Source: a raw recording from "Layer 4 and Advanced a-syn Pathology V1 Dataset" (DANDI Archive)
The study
Alpha-synuclein preformed fibrils, which seed Lewy-like aggregates, were injected into mouse primary visual cortex (V1), and neuronal calcium was imaged there in vivo months later. The collection follows layer 4 activity at 3-6 months and another mouse line at an advanced stage.

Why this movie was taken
It is one of many runs, not chosen for its content. It is a spontaneous activity run in live Scnn1a-Cre:GCaMP8s mouse 1149, 5 months after injection; the file does not say whether fibrils or control. Two-photon imaging of GCaMP8s, targeted mainly to layer 4 excitatory neurons, brightens when they fire; aggregates are not labelled. Left: fluorescence, fixed contrast. Right: same field, dF/F against each pixel's 30th percentile in this clip, 0% (black) to +80% (white); fine speckle is noise, embossed edges are tissue motion. The clip is 150 frames, 0-59.6 s, 0.4 s apart, each averaging 4 raw frames (10 Hz), from raw frames 1182-1781 of 3000. Frames were rigidly aligned (largest shift 3 px), resized and smoothed; bleaching is uncorrected. Brief events are blurred by averaging. Spatial scale is not recorded; the picture may be rotated or mirrored.

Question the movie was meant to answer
Which cells, if any, change in calcium signal without a stated stimulus, when, and are changes isolated or shared across the field?

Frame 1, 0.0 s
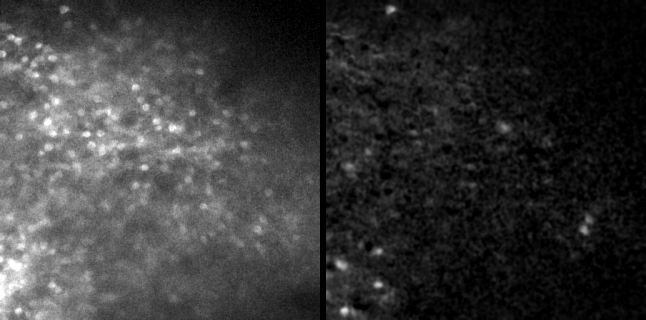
Layer 4 excitatory neurons of mouse V1 are being watched here in the living brain. They normally receive visual input from the thalamus, excite one another locally and pass activity mainly to layer 2/3, while inhibitory interneurons, which this line is not designed to label, hold their firing in check. When a labelled neuron spikes, calcium enters through voltage-gated channels and binds GCaMP8s, so its soma brightens, then fades as calcium is pumped out. Without a stated stimulus, firing should reflect recurrent activity, arousal and any ambient input. The run asks which cells fire and whether they do so alone or together; since fibril or control treatment is unknown, no activity pattern can be assigned to pathology.

At this moment the network is mostly quiet, with sparse activity. Many somata fluoresce in a dense band, yet most sit near their own baseline in dF/F, so their brightness probably reflects expression level, resting calcium and focus. About four cells in the other brightly labelled patch are clearly raised, along with an adjacent pair far across the field and a few isolated cells. They may be firing now or still clearing calcium from earlier spikes. The diffuse haze, probably neuropil and out-of-focus cells, shows no strong shared rise.

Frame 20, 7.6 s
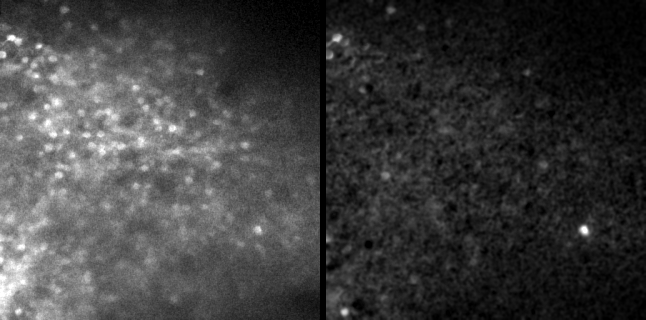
Activity has shifted from a small group of cells to one persistently active neuron. Three of the four raised cells in the brightly labelled patch lost most of their signal within about 2.4 s, which suggests that they were clearing calcium after earlier spikes; the fourth fluctuates but remains raised. The distant pair first faded together, to near baseline by 0.8 s. One of the two then rose again within 0.4 s at 1.6 s, reached its plateau by 2.0 s and has stayed high since, so this is new firing rather than leftover calcium. GCaMP8s usually decays in well under a second after brief firing, so more than 5 s of elevation probably means repeated spiking, though slow calcium clearance could contribute. Its neighbour's silence argues against a shared local drive.

Elsewhere, single cells rise weakly and briefly. At 7.6 s one neuron at the edge of the dense band jumps from near baseline in a single 0.4 s step. The diffuse signal vanished from 0.4 to 1.2 s and swelled at about 1.6, 4.6, 6.4 and 7.6 s. Shared neuropil input or arousal could do this, but so could small focus shifts, so it is not clear evidence of synchronous firing.

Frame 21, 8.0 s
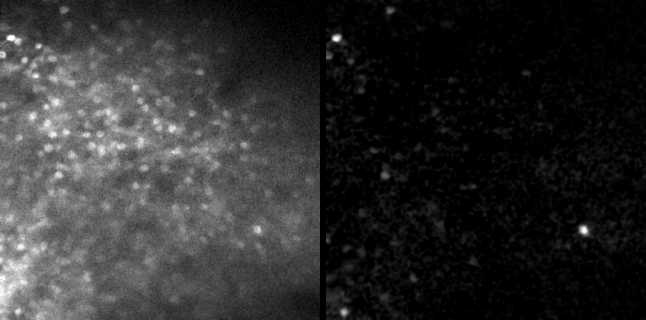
The shared background signal fell within 0.4 s, while the few active neurons kept most of their calcium signal. The haze dimmed across almost the whole field, between cells and over quiet somata alike. A synchronous loss of neuropil input is one reading, since in V1 layer 2/3 neuropil calcium fluctuates coherently over at least 200 µm (PMC5519560). The tissue also shifted slightly, by much less than a cell's width, and swings of this size have come with even less sideways movement, so displacement is not shown to be the cause. A small change of depth still cannot be excluded.

The distant neuron stays strongly raised beside its quiet neighbour, so its calcium elevation is not simply a reflection of the background. The raised cell in the brightly labelled patch and another below the dense band also persist. The neuron at the band's edge, which switched on 0.4 s earlier, rises further as its surroundings dim, so fresh spiking is the likely cause. Somatic activity remains sparse, with no sign of recruitment across the population.

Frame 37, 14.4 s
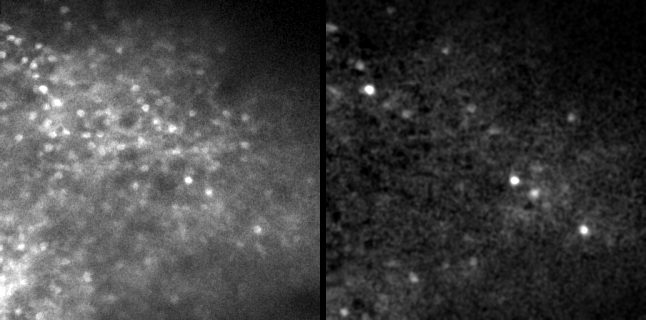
Activity has spread to small groups of neurons recruited at different times. At 8.8 s an adjoining pair near one end of the dense band switched on within 0.4 s, and a few nearby cells rose with it. Most of this group faded by 12.4 s, but from 13.2 s one member of the pair climbed again and was strongly raised by 14.4 s, pointing to fresh spiking rather than slow clearance. Two cells just below the band rose together at 10.0 s. One soon became much the stronger, peaking near 11 s, dipping and rebounding by 14.4 s, while its neighbour grew more slowly but rebounded at the same time. Shared input reaching cells of differing excitability could explain a common onset with different strengths, though connections cannot be seen here. Two more cells beside the brightly labelled patch burst at about 10.8 s and then declined over a few seconds.

The distant neuron remains raised, dipping and recovering, which favours repeated spiking over one slow decay. Haze rose at 10.0 and 14.4 s, in step with the onset and the rebound of the cells below the band, so common input or arousal may contribute, but a focus shift remains possible. Most somata stayed quiet.

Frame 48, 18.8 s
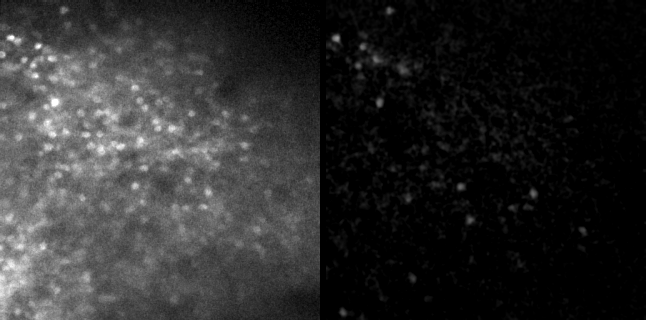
The network passed through a burst of shared activity, then dimmed close to baseline. From 14.8 s, cells below the dense band, at both its ends and near the brightly labelled patch were raised together as haze rose across the field, both strongest at about 15 s. Most somata did not join, and many brightened less than the neuropil around them. The tissue moved slightly, but a focus shift alone poorly explains such selective brightening, so common input or arousal probably helped drive these cells.

The field-wide haze fell by 16.0 s. At 16.8 s it strengthened only around the dense band, where a different small cluster brightened and then faded by 18.0 s, while one neuron at the band's edge stayed high from 15.2 to about 18 s. Such local haze beside newly active cells is what neuropil input would produce. This succession suggests that activity moved between local groups, though their connections cannot be seen.

The distant neuron, persistently active until now, dimmed over about 3 s from 15.6 s and is only faintly raised at 18.8 s. That is slower than GCaMP8s usually decays after brief firing, so its spiking probably tapered off. Since other active cells and the haze also faded, shared drive may have been withdrawn, but focus could contribute.

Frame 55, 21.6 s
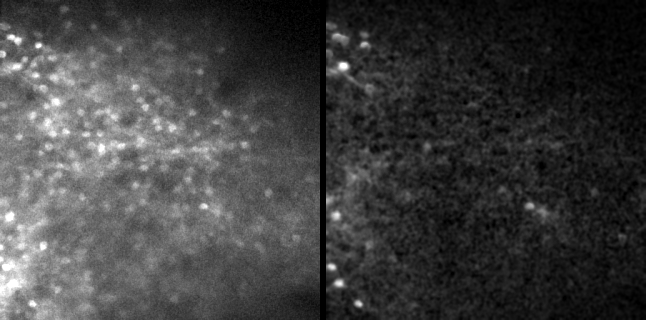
The network first fell fully silent, then a new set of neurons switched on almost together. By 20.0 s almost every soma and the haze were near or below baseline, and the distant neuron had lost its last signal, consistent with its spiking stopping. At 20.4 s, within one 0.4 s step, cells in the brightly labelled patch, others at one end of the dense band and one below it rose along with a brief pulse of haze. The haze was gone at 20.8 s, yet these cells held or gained signal, so it did not create them. Several brightened further by 21.6 s, as haze built up near the first two groups and then over nearly the whole field.

One neuron at the band's end brightened steeply between 20.8 and 21.6 s, along with a thin process, probably a dendrite, as expected if spikes opened calcium channels there too.

The tissue made its largest shift yet as this began, and quiet cells are changing slowly in brightness, some up and some down, through these seconds. A small change of plane may therefore have helped to exchange the visible active cells. Movement of the mouse could also raise arousal and drive cortex, but behaviour is not recorded here.

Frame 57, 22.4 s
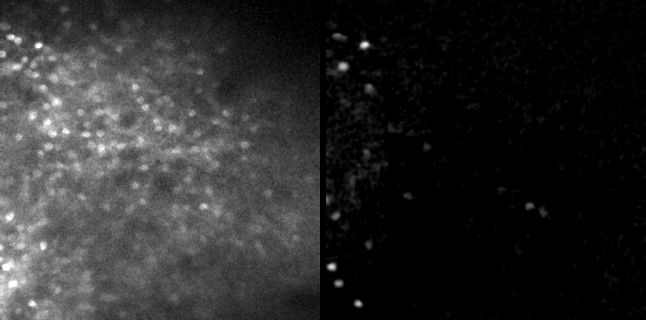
The shared rise has collapsed while individual neurons follow separate courses. The haze fell in two steps within 0.8 s, leaving a faint remnant between the brightly labelled patch and the nearby end of the dense band. Withdrawal of neuropil input could explain this, with the last activity lingering near the active cells, but a return toward an earlier focal plane remains possible.

At the band's end, the neuron that had risen steeply is losing calcium signal while a neighbour brightens through 22.4 s. These opposite changes are hard to explain by a uniform background fall and suggest fresh spiking in the neighbour. The first cell's process has faded, perhaps because thin dendrites clear calcium quickly, or because it sank with the haze. In the bright patch, two cells peaked together near 22.0 s and keep most of that signal, while others have been declining since 21.6 s. The pair below the band is also fading. Several weakly raised cells now stand out mainly because their surroundings darkened, so they are not clear new recruits.

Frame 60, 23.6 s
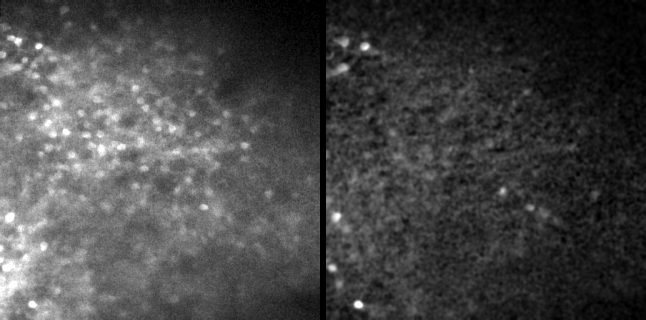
The network quietened for 0.8 s, then a shared rise returned within one 0.4 s step, reaching much the same groups as the burst near 21.6 s. Through 23.2 s the active neurons at the band's end, in the bright patch and below the band faded together with the last haze, consistent with spiking stopping and calcium being cleared. At 23.6 s haze returned across nearly the whole field. Two cells in or beside the patch brightened far above it, and a cell beside the pair below the band, barely raised before, now stands out. The band's-end neuron gained little more than its surroundings.

Such unequal brightening is compatible with a new volley of spikes, perhaps from shared input or arousal reaching the same excitable cells. But the tissue moved again, by one of the largest shifts in the run so far, and signal beside the pair below the band is smeared into a streak. Repeated appearance of the same cells could also follow from repeated displacement. Part of the haze and of the recruitment may therefore be a change of plane. Most somata barely exceed the haze, so population-wide firing is not shown.

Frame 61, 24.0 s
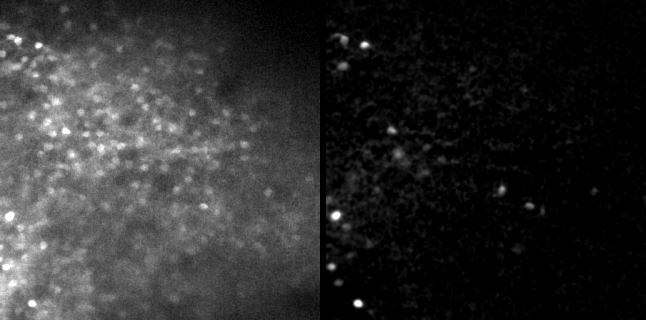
The shared rise ended within 0.4 s, leaving a sparse set of neurons with most of their calcium signal. Haze fell almost everywhere, with a weak remnant around the dense band, while two cells in or beside the bright patch and one at the band's end stayed strongly raised. Their persistence shows that their signal did not simply come from the haze and fits recent or continuing spikes, with calcium not yet cleared.

The tissue also settled: cells smeared at 23.6 s regained compact shapes. A return toward the usual focal plane may therefore explain some of the haze's loss. Fading neuropil input is an equally open cause, since the haze has also swung up and down when the tissue hardly moved.

Inside the dense band, one neuron that had partly emerged from the haze brightened as its surroundings dimmed, so it probably fired, though refocusing could have sharpened it. A diffuse neighbour roughly held its level and mainly gained contrast. The two cells below the band dimmed less than the haze and remain raised. Most somata stay quiet, so selective firing is better supported than a population-wide volley.

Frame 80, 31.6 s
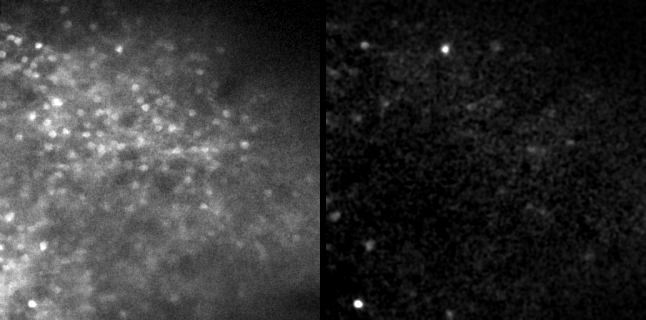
The sparse active group kept firing for about 4 s and then mostly wound down, leaving one persistent neuron and one new recruit. The neuron at the band's end stayed strongly raised through 28.0 s, as did two cells in or beside the bright patch, although the haze rose, vanished and returned. GCaMP8s should clear sooner after one brief volley, so continued spiking is now better supported than leftover calcium from 23.6 s.

Below the band, one cell brightened by 25.2 s while its neighbour faded, again showing separate firing. Most of these cells, including those inside the band, dimmed between 28.0 and 30.4 s. Fine embossing at 29.2 s shows tissue movement, but one patch cell stayed bright throughout, so a uniform loss of focus cannot explain the decline; reduced local drive probably contributed.

A neuron along the band's upper margin first gave a short, moderate rise around 27.6 s, fell back by 28.4 s and hovered weakly, then brightened steeply within 0.4 s at 31.6 s with only faint haze and quiet surroundings. This fits an isolated spike burst rather than a shared volley.

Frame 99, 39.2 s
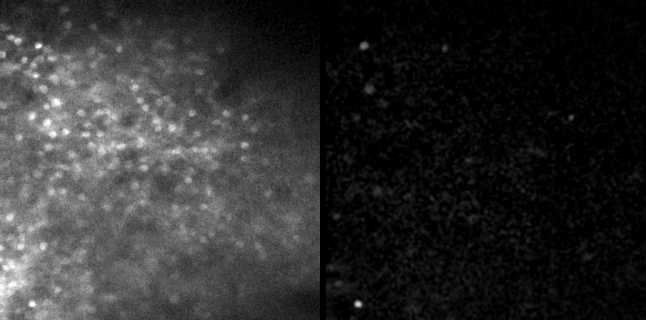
Sparse firing widened into another shared episode near 34.0 s, then tapered off, leaving one strongly raised neuron in the bright patch. By 32.8 s a cell near the band's end closer to that patch had risen. At the band's far end three neighbours joined one by one, at about 32.4, 33.2 and 34.0 s, and a cell below the near end rose at 33.2 s. Haze rose too, with embossed edges at 34.0 s showing tissue movement, so arousal or common input may have recruited these cells, although a focus shift could have added signal.

The haze had gone by 35.2 s, yet two far-end cells stayed bright while the third dimmed sharply, which favours separate spiking over one background change. The upper-margin neuron stayed high through 34.4 s and faded over several seconds, so its earlier burst grew into sustained firing that probably tapered. Haze jumped back at 36.0 s and rose faintly at 38.0 s, but most cells gained little beyond it, so a shared background rise need not bring recruitment. The patch neuron, active almost continuously since about 21 s, outlasted everything and only wavered late, so repeated spiking probably sustained its calcium without field-wide drive.

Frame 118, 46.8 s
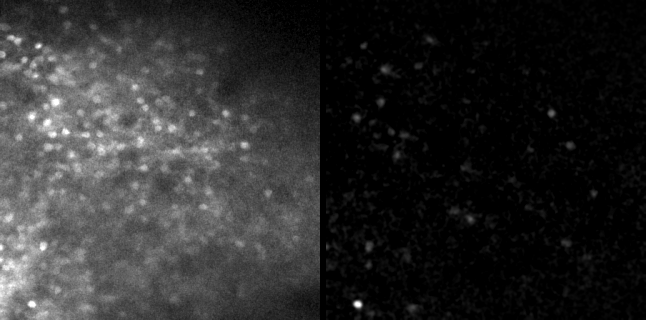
Firing spread again as a staggered sequence of cells, while the bright-patch neuron stayed strongly raised throughout. The neuron at the band's end nearer that patch, which fired from about 21 to 29 s and had since fallen quiet, brightened steeply within 0.4 s at 41.2 s. Haze appeared with it almost only around that end of the band, where other cells also rose, as local neuropil input would produce. It stayed high for about 2 s and had largely faded by 44.4 s, which fits a short spike burst. At 42.4 s two far-end neurons joined, one strongly, and by 43.2 s one near-end neighbour had fallen silent as another brightened.

This recruitment peaked near 42.8 s, just after haze had spread more widely at 42.0 to 42.4 s and while it was already falling. By 43.2 s the haze was gone, yet most of the recruited cells stayed raised, so their signal cannot be background alone. A further haze rise at 44.4 s brought no comparable recruitment. Loose common input reaching cells of differing excitability is plausible.

By 46.8 s many scattered cells remained only weakly raised, probably tapering off. The patch neuron's signal has now lasted about 25 s with few dips, which supports continued spiking independent of these episodes.

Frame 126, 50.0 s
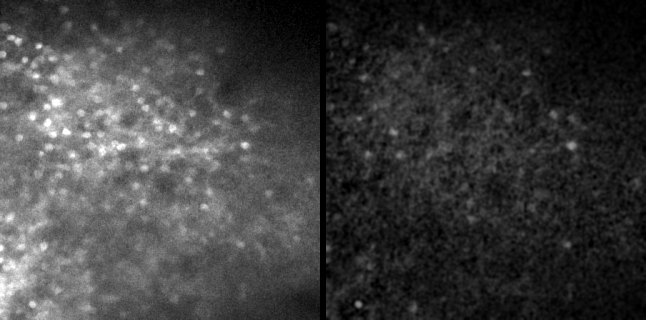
The longest-firing neuron is winding down while the rest of the network stays sparsely active under two returns of haze. The bright-patch neuron began to lose calcium signal after about 46.8 s, steadied at 48.0 to 48.4 s and had sunk to about half its earlier level by 50.0 s. A fall spread over some 3 s is far slower than GCaMP8s clearance after one brief burst, so its spiking probably tapered. It gained almost nothing when haze returned at 50.0 s, which again separates it from field-wide drive, though a focus shift could add to the loss.

Elsewhere the scattered cells left from the last episode faded. A far-end neuron nearly fell silent at 47.2 s, rose again with the haze at 48.0 s, more than its surroundings, and stayed raised, suggesting renewed spiking. A cell beyond it stood out most at 48.4 s and then faded, while one near-end cell remained raised from 48.0 s and neighbours joined weakly by 50.0 s.

Embossed edges at 48.0 s show tissue movement, so the haze may be partly a plane change. Few somata exceed it, and no population-wide volley is evident.

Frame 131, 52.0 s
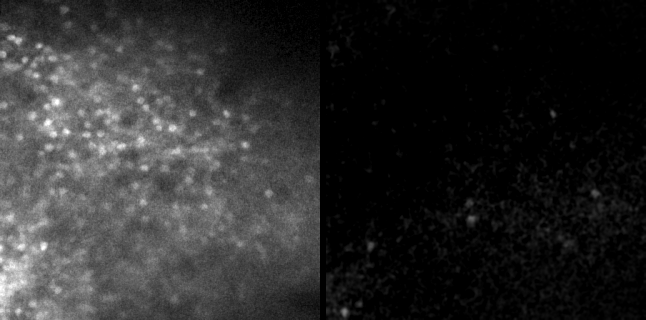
A last staggered set of brief bursts gave way to near silence in the dense band. By 50.8 s, as haze fell, a neuron beyond the band's far end brightened steeply within 0.4 s and a far-end cell rose with it, while the far-end neuron raised earlier was already fading. The cell below the band and one at the edge of the bright patch followed, strongest around 51.2 to 51.6 s. Onset against falling haze points to real spiking, and the decline of the first neuron over about 1.2 s fits a short burst followed by calcium clearance.

Haze returned around the band at 51.2 s without matching recruitment there, then vanished. By 52.0 s nearly all somata in the band sit at or below baseline, much as at 20.0 s. Weak signal remains only below the band, beyond its end and in the patch, where the long-firing neuron has nearly gone quiet. Shared drive was probably withdrawn; the band's cells still look sharp, but a slight focus or tilt change could deepen the uneven dimming.

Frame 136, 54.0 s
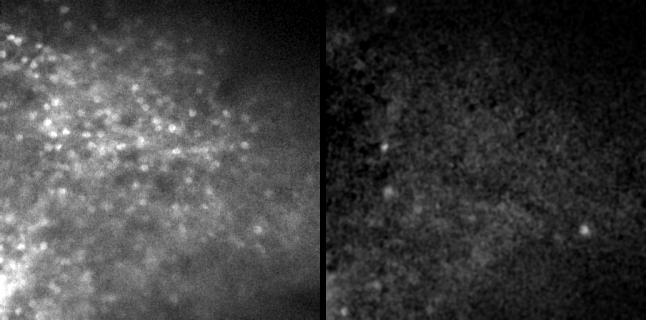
The near silence broke into a few separate single-cell bursts, with no clear volley across the population. One patch cell, rising since about 51 s, peaked at 52.4 s as haze rose across the field, then faded through 53.6 s. A neuron between the dense band and the bright patch, barely raised at 52.4 s, jumped strongly by 52.8 s while the haze was easing, then lost signal through 53.6 s against a nearly silent background. That course fits a short spike burst, with calcium clearance or a few trailing spikes behind it.

At 54.0 s haze returned within one step, and two other neurons rose well above it: one at the band's patch-side end and one far across the field. Their distance apart could reflect shared input or arousal. Almost all somata brightened a little with the haze and none clearly dimmed, so there is no exchange of cells at this step to mark a sudden change of plane. Over the past 2 s, though, quiet cells have drifted in brightness back toward the pattern they had before 20 s, so a slow change of plane may be bringing some cells back into view. Most somata do not exceed the haze.

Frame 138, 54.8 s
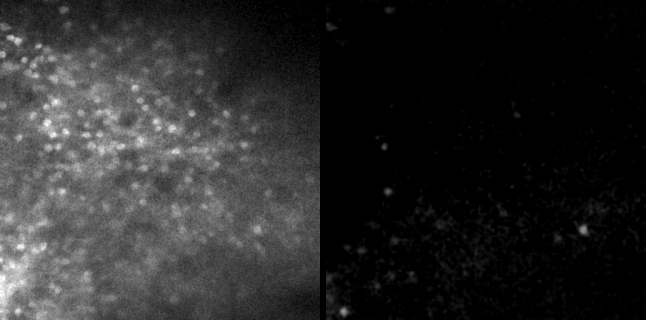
The shared rise ended in two steps over 0.8 s, but the neurons that stood out within it kept much of their calcium signal. The distant neuron dimmed only modestly and remains clearly raised, while the one at the band's patch-side end faded faster. Their persistence after the haze left weakens the idea that a brief plane change alone brought them into view, and fits real spiking, with the distant cell probably firing longer. The neuron between the band and the patch, which burst at 52.8 s, also retains a moderate signal.

The haze drained first from the dense band and lingers faintly below it, toward the patch and around the distant neuron. Neuropil input may be outlasting there, but uneven refocusing or a slight tilt could produce the same pattern. One patch cell holds a moderate, steady signal through the fall of the haze, which fits low-rate continued spiking; weaker neighbours mainly gain contrast. Nearly all band somata are at or below baseline, so firing is again sparse.

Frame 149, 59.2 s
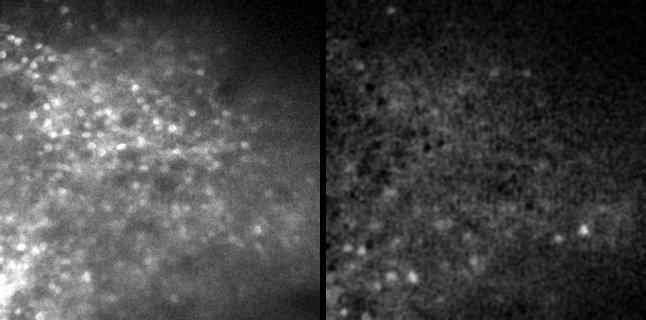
The network went nearly silent for about 2 s, then activity in and around the patch came up in two waves of shared rise. By 56.8 s the band's somata and most patch cells were at or below baseline. The distant neuron dimmed but stayed raised without haze, consistent with low-rate continued spiking, and one patch cell held a modest signal.

At 57.2 s haze spread over much of the field. By 57.6 s it had drained from the band while several cells in and around the patch, and the distant neuron, brightened further. Opposite changes in two regions are hard to explain by one uniform background and suggest local activity, though a tilt could mimic them. The haze was gone at 58.0 s, yet several of these cells kept about half their signal, as lingering calcium would.

Both haze and cells then climbed again, peaking at 59.2 s when almost all band somata rose modestly too. Arousal or common input could re-excite the same cells. The tissue moved little between the waves. A dark spot beside one bright patch cell is a labelled soma that did not share the haze, also seen in earlier rises, so it is not evidence of displacement. Most somata gained no more than their surroundings, so no population-wide volley is shown.

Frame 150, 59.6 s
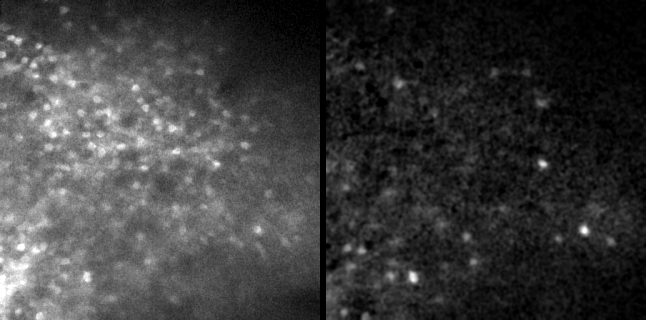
The shared rise eased by nearly half within 0.4 s as one more neuron began to fire and several others stood out. Haze fell but remains over much of the field, and most band somata dimmed with it from a modestly raised level. Fading neuropil input or a small depth change could each do this; sideways movement was slight. A neuron at the band's lower margin, toward the distant neuron, went from the level of its surroundings to strongly raised as they dimmed. Its brightening in raw fluorescence too favours a spike burst, but the clip ends before its decay can be seen.

The distant neuron and one cell beside the patch gained signal as the haze fell, which supports real spiking in both. A few scattered cells rose more weakly, some perhaps only in contrast.

Over this minute, firing was sparse and staggered, with loosely shared episodes, some of them accompanied by tissue movement. No convincing population-wide volley occurred, and nothing here can be assigned to fibrils.

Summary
Layer 4 excitatory neurons of V1 receive thalamic input and excite one another locally. Spiking admits calcium, which brightens GCaMP8s. Over this minute firing was sparse and staggered. One distant neuron kept high calcium until about 18 s beside a neighbour that soon went quiet, and small groups joined from 8.8 s to a shared episode near 15 s. After near silence at 20.0 s, a new set of cells switched on at 20.4 s and rose again within shared haze at 21.6 and 23.6 s. One patch neuron then held high calcium almost without a break from about 21 to 49 s, others stayed active until about 28 s, and an upper-margin neuron burst at 31.6 s. Looser episodes followed near 34 and 42.8 s. The band quietened at 52.0 s, separate bursts followed, and shared haze returned in two waves, from 57.2 s and peaking at 59.2 s. Common input or arousal probably helped, but tissue movement accompanied some episodes. Fibril treatment is unknown, so none of this can be assigned to pathology.

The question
The movie answers this partly. It clearly shows individual neurons changing: the upper-margin and patch cells at 31.6 s, and the distant neuron at 3.2 and 54.8 s, all against quiet surroundings. Activity ranged from isolated cells to small, loosely overlapping groups, with most somata quiet. In the episode near 42.8 s haze came first and had gone by 43.2 s, while the recruited cells stayed raised, so background cannot explain them. Whether the field-wide rises are shared neural activity remains unresolved: large displacement coincided with those at 20.4, 23.6 and 34.0 s, but others came with almost none. No population-wide volley was convincing. Onsets within 0.4 s, spike counts and unlabelled cells cannot be resolved, and visual input and behaviour are unknown.

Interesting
1. Single neurons held high calcium for many seconds beside quiet neighbours, one in the patch for nearly 30 s. The distant cell, active until about 18 s and silent at 20.0 s, was active again from 54.0 s. Quiet cells also changed in brightness, some up and some down, between about 16 and 24 s and partly reverted after 51 s, so a slow change of plane may have influenced which cells seemed active when. Sustained firing states remain the likelier cause of the fluctuating signals; slow calcium clearance is another. Volumetric imaging with targeted electrical recording would separate these.

2. Neighbours shared onsets but not time courses: two cells below the band rose together at 10.0 s with different strengths, while cells recruited from 32 to 34 s and 41 to 43 s joined one after another. Shared input reaching cells of differing excitability could explain this; I am moderately confident of the staggering, less of the cause. Faster imaging across all 3000 raw frames, then holographic stimulation of single cells, would test repeatable order and local coupling.

3. Shared haze was only loosely tied to tissue movement. Equally large swings occurred here with hardly any sideways shift, and in another mouse of this collection whose tissue barely moved. Some haze was local, as around one end of the band at 41.2 s. In V1 layer 2/3, neuropil calcium is known to fluctuate coherently over at least 200 µm (PMC5519560), so a neural contribution is plausible, but depth shifts, which can change fluorescence when a mouse runs (PMC7318612), cannot be seen here. A calcium-insensitive second fluorophore, with pupil and running records, would test it.

